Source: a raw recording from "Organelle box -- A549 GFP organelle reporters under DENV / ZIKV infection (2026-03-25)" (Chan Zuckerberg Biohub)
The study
Live human A549 lung adenocarcinoma cells, each well carrying one GFP-tagged organelle marker (NPM1, H2BC21, ACTB, SLC3A2 or G3BP1), were imaged in 3D every 6 hours on a spinning-disk confocal: two uninfected wells, one with dengue and one with Zika virus per marker.

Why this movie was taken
It is one field of many in a survey of organelle markers during infection, not chosen for what it shows. This is Zika well D5 (9 fields filmed; fields may overlap and are not independent replicates). Left: GFP-tagged G3BP1, a marker for stress granules, as the archive's maximum projection, which may not span the full cell depth; size reduced, gamma 0.7, fixed contrast, brightest parts can saturate. Right: label-free phase, one plane, reconstructed from brightfield. Scale 0.353 µm per pixel. Only 4 frames, at 0, 6, 12 and 18 h after the first; virus was added a few hours before filming, at an unstated dose. No channel reports which cells are infected. Cells can move, divide or detach unseen between frames. No correction for bleaching, drift or focus was added. Dengue and uninfected fields share the marker and layout.

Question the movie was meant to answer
Does the distribution or brightness of G3BP1, or the shape and number of cells, change over 18 h in a Zika-exposed well, and if so, when and in which cells?

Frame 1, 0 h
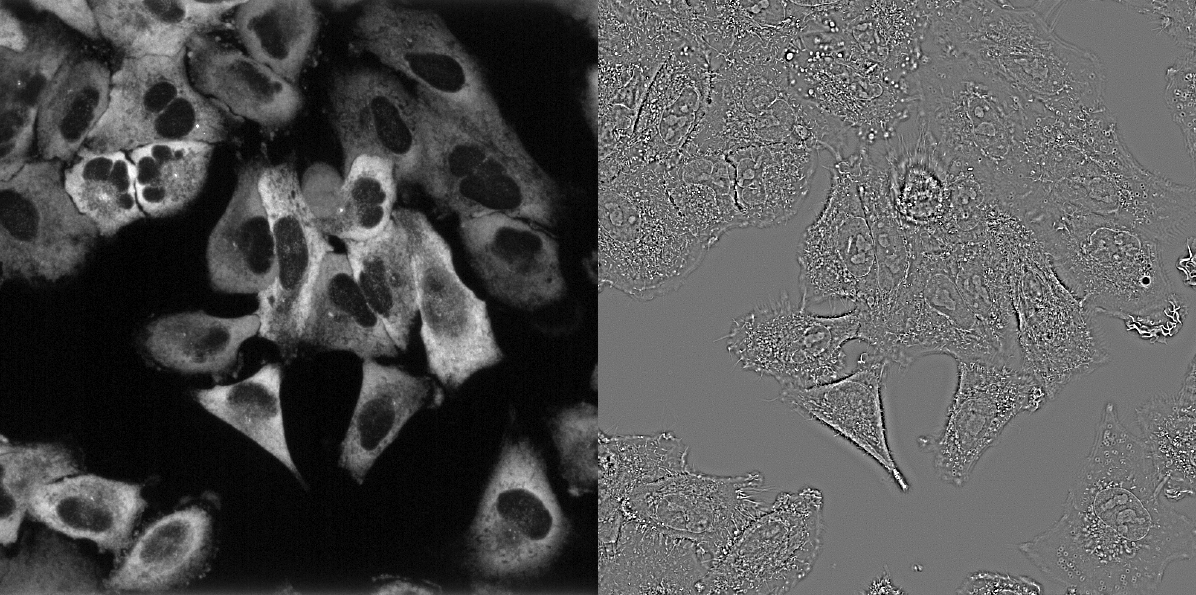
The A549 cells, lung epithelial tumour cells, grow here as flat islands with open substrate between them, and G3BP1 is mostly dispersed in their cytoplasm. G3BP1 is an RNA-binding protein. In other work, stress that phosphorylates eIF2α stalls translation initiation, and G3BP1 then condenses with the released mRNA into stress granules. Zika's double-stranded RNA can trigger this through the kinase PKR, yet Zika is also reported to suppress granules and use G3BP1 for its own replication. So the movie tests whether G3BP1 condenses, changes level or stays diffuse, and whether cells survive.

Now, a few hours after virus was added, nearly every cell shows smooth to finely mottled cytoplasmic G3BP1 and dark nuclei that exclude it. A few cells hold one or several tiny puncta, too sparse to indicate a broad stress response. G3BP1 signal differs severalfold between neighbours, probably reflecting tag expression and cell thickness rather than infection. Several cells have lobed or multiple nuclei, including a bright adjacent pair, probably daughters of a faulty division. One rounded cell in the central island has retraction fibres in phase and even G3BP1 without a nuclear shadow, suggesting mitosis, though a detaching cell is possible. Nothing yet identifies which cells are infected.

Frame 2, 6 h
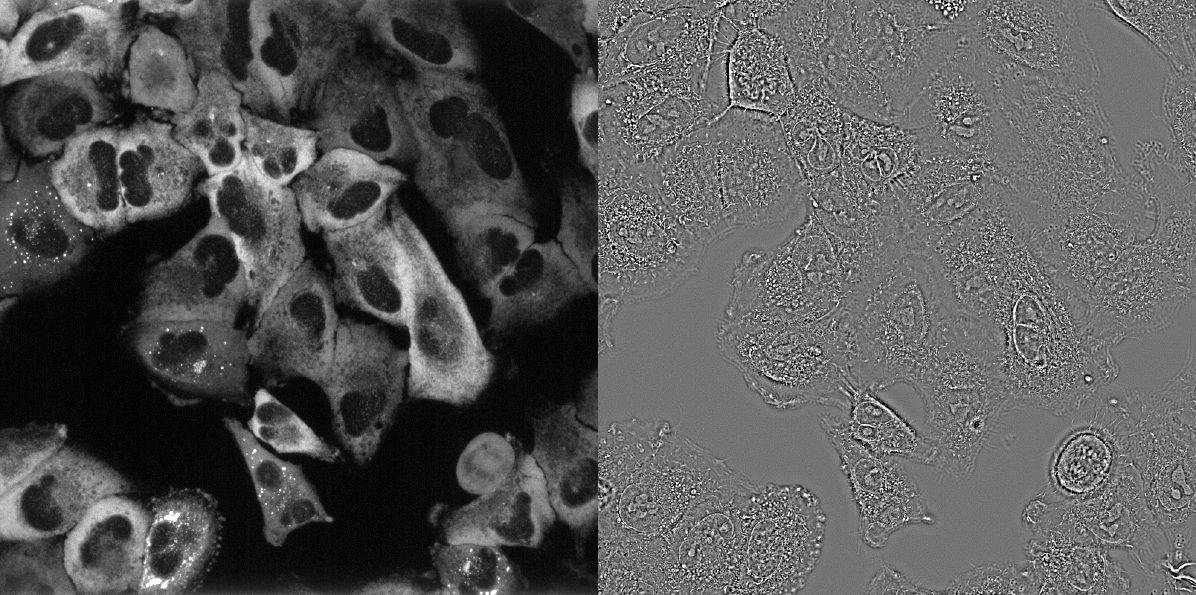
G3BP1 has condensed in a minority of cells while their neighbours stay diffuse. About five cells now carry many bright cytoplasmic puncta. At least three, at the left edge, the lower-left tip of the central island and the lower-left group, appear to be cells that were nearly smooth at 0 h. Uninfected fields at this time show no such cells. The patchy onset suggests a trigger inside individual cells, plausibly viral RNA, though no channel confirms infection.

Most puncta are small and round, under about 1 µm across. They could be stress granules, in which G3BP1 gathers around mRNA released from stalled ribosomes after PKR acts. A549 cells given double-stranded RNA instead form RNase L-dependent bodies, small spherical G3BP1 foci that arise as mRNA is degraded and need no PKR (PMC7008361, PMC10830107). G3BP1 alone cannot tell them apart. The island cell also gathers puncta in a tight cluster beside its lobed nucleus.

High G3BP1 alone does not explain the response, since dim cells form puncta while brighter neighbours do not. Grey cytoplasm between puncta shows that much G3BP1 remains soluble. The lower-left cell has larger, irregular masses, so its response is probably the strongest; its beaded margin was present at 0 h and is no sign of stress.

Most cells remain spread. The earlier rounded cell is gone, and a new one, probably mitotic, has appeared at lower right.

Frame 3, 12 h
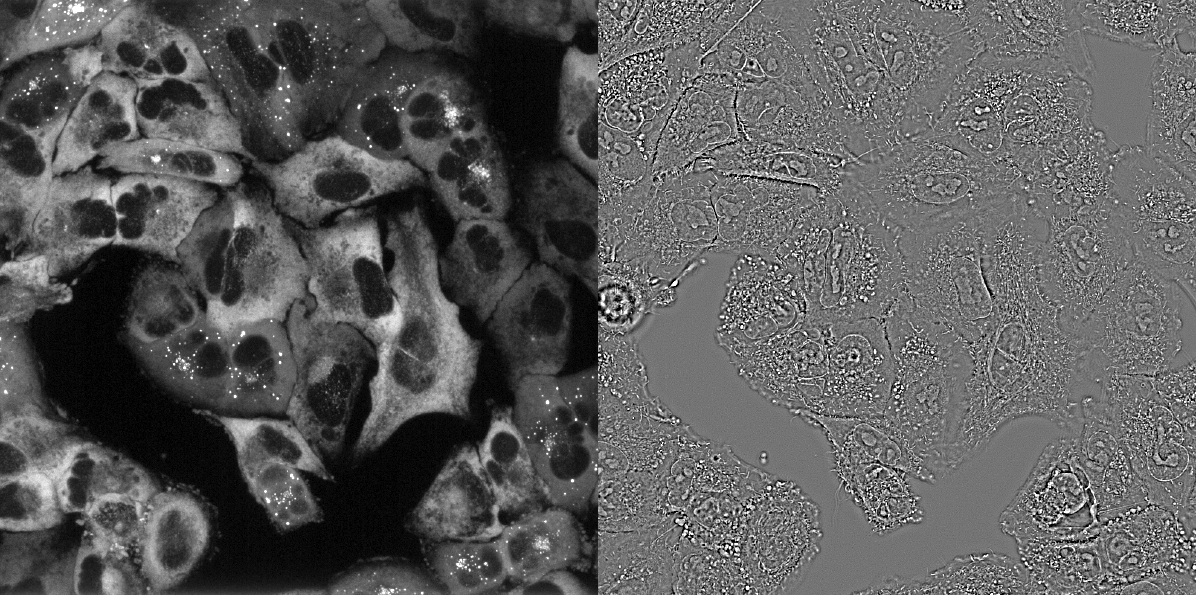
G3BP1 condensation has spread: about fifteen cells now carry puncta, up from about five. They include the large binucleate cell at the top and the lobed cells at upper right. The bright joined pair and most other bright neighbours remain largely diffuse, so the trigger still acts cell by cell. Infection reaching different cells at different times could produce this. Uninfected fields stay diffuse at this time, so culture and imaging alone are unlikely causes, but cells moving in add to the count.

In the central island, two adjacent dim cells now occupy the place of the granule-bearing cell, each with scattered puncta and a cluster beside the nucleus. They are probably its daughters, which would mean puncta do not prevent division. The juxtanuclear cluster recurs in several other cells. Condensates may gather near the centrosome, or G3BP1 may be at viral replication sites. Evidence on the latter conflicts: G3BP1 overlapped Zika double-stranded RNA in one study (PMC6613768) but was not enriched in replication organelles in A549 cells (PMC10830107).

Puncta persist in the lower tip cell. The clumped lower-left cell is no longer recognisable; close to its place lies a shrunken, grainy cell with ragged, puncta-bearing fragments, possibly its dying remains. At the left edge a rounded cell with a beaded tail occupies the area of the earlier punctate cell; whether it is dividing or dying is unclear. Most cells stay spread, without widespread death.

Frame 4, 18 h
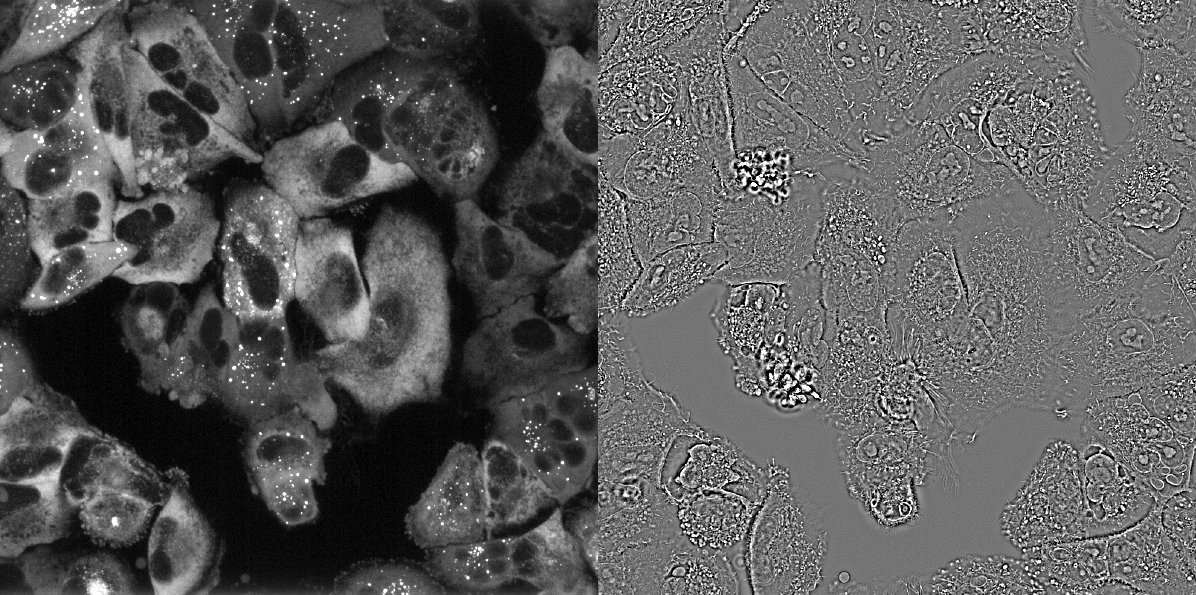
G3BP1 condensation now reaches further, to roughly twenty cells, and cell injury becomes unmistakable. In the central island, a bright cell is packed with puncta where only diffuse cytoplasm stood at 12 h. It is probably one of the two overlapping cells there, though it could have moved in. More cells along the left side also carry puncta.

Of the two probable sisters, one remains spread, its juxtanuclear cluster loosened into scattered puncta. Near the other's place lie a smooth cell with a lobed nucleus and a mass of blebs that still contains puncta, so the sister may have died, but the blebs could belong to another neighbour. A second blebbing cell lies at upper left, and a third cell, at the foot of the island, has rounded up on retraction fibres. Blebbing suggests apoptosis, in which actomyosin contraction pushes out the membrane. Prolonged stress or infection could cause it, but two deaths do not establish either.

At upper right, the former cluster-bearing area holds a cell riddled with dark compartments, either vacuoles, which Zika can derive from the endoplasmic reticulum in other cells (PMC6971992), or nuclear lobes and fragments. Several bright cells stay smooth and spread, so expression level still does not predict condensation. Another field of this Zika well shows the same spread of puncta, while three fields from two uninfected wells stay diffuse throughout. This links condensation to the Zika well, but no label shows which cells are infected.

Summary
G3BP1 is an RNA-binding protein. In other work, it condenses with untranslated mRNA into stress granules when translation initiation stalls, as when PKR senses viral RNA, although Zika is also reported to suppress granules and exploit G3BP1. A549 cells given double-stranded RNA instead form small G3BP1-containing bodies that depend on RNase L (PMC7008361). At 0 h, already hours after virus addition, nearly all these cells held G3BP1 dispersed through the cytoplasm, with only sparse tiny puncta, as in uninfected wells. By 6 h about five cells carried many puncta beside diffuse neighbours. By 12 h about fifteen did, and by 18 h about twenty, including a bright cell in the central island, while other bright cells stayed smooth. The density of grouped puncta over cell area rose more than fivefold. Infection arriving at different times is one plausible cause of the patchy spread. Cells moved and probably divided while most stayed spread. A shrunken lower-left cell at 12 h may have been dying; blebbing, which suggests apoptosis, was clear only at 18 h, in two places, one of them close to where a puncta-bearing cell had been.

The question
Largely answered for G3BP1. Its distribution changes: it is largely diffuse at 0 h, then punctate in a growing minority at 6, 12 and 18 h. A second field of this Zika well repeats the rise, three fields from two uninfected wells show none, and one dengue field shows only a few punctate cells. Both dim and bright cells are affected, so expression level does not predict which respond. Typical G3BP1 brightness falls by less than 10%, much as in uninfected fields, and bright puncta reflect local concentration, not necessarily more protein. Most cells keep their spread shape, with two blebbing masses at 18 h. Exact cell number cannot be judged because cells cross the field edges, divide and overlap, but the area they cover grows from about half to nearly three-quarters of the field; uninfected fields also fill in, so there is no large net loss. The change goes with the Zika well, but there is only one such well, and no label shows whether the responding cells are the infected ones or whether the puncta are stress granules or RNase L-dependent bodies.

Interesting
1. Puncta form tight juxtanuclear clusters, first in the island cell at 6 h and in several cells at 12 h; in the surviving probable sister they are scattered by 18 h. They could be stress granules or RNase L-dependent bodies gathered near the centrosome, or G3BP1 at replication sites. I am confident of the clusters, not their identity. Staining for dsRNA, TIA1 (weakly enriched in RNase L-dependent bodies), PABPC1 and a centrosome marker, and repeating the experiment in A549 cells lacking RNase L or PKR, would separate these.

2. Two probable sisters share puncta at 12 h, but at 18 h one remains spread and blebs containing puncta lie near the other's place. Inherited infection may lead to different fates, but both the lineage and the owner of the blebs are uncertain. Imaging every 10 minutes with viral and caspase reporters would test this.

3. Lobed or multiple nuclei are common from 0 h, and some such cells later carry puncta, including the large binucleate cell. They are also common in uninfected wells, so they belong to this cell line or its handling rather than to Zika. Whether they affect infection or G3BP1 condensation is a guess, testable by scoring nuclei, viral antigen and puncta across infected and uninfected wells.

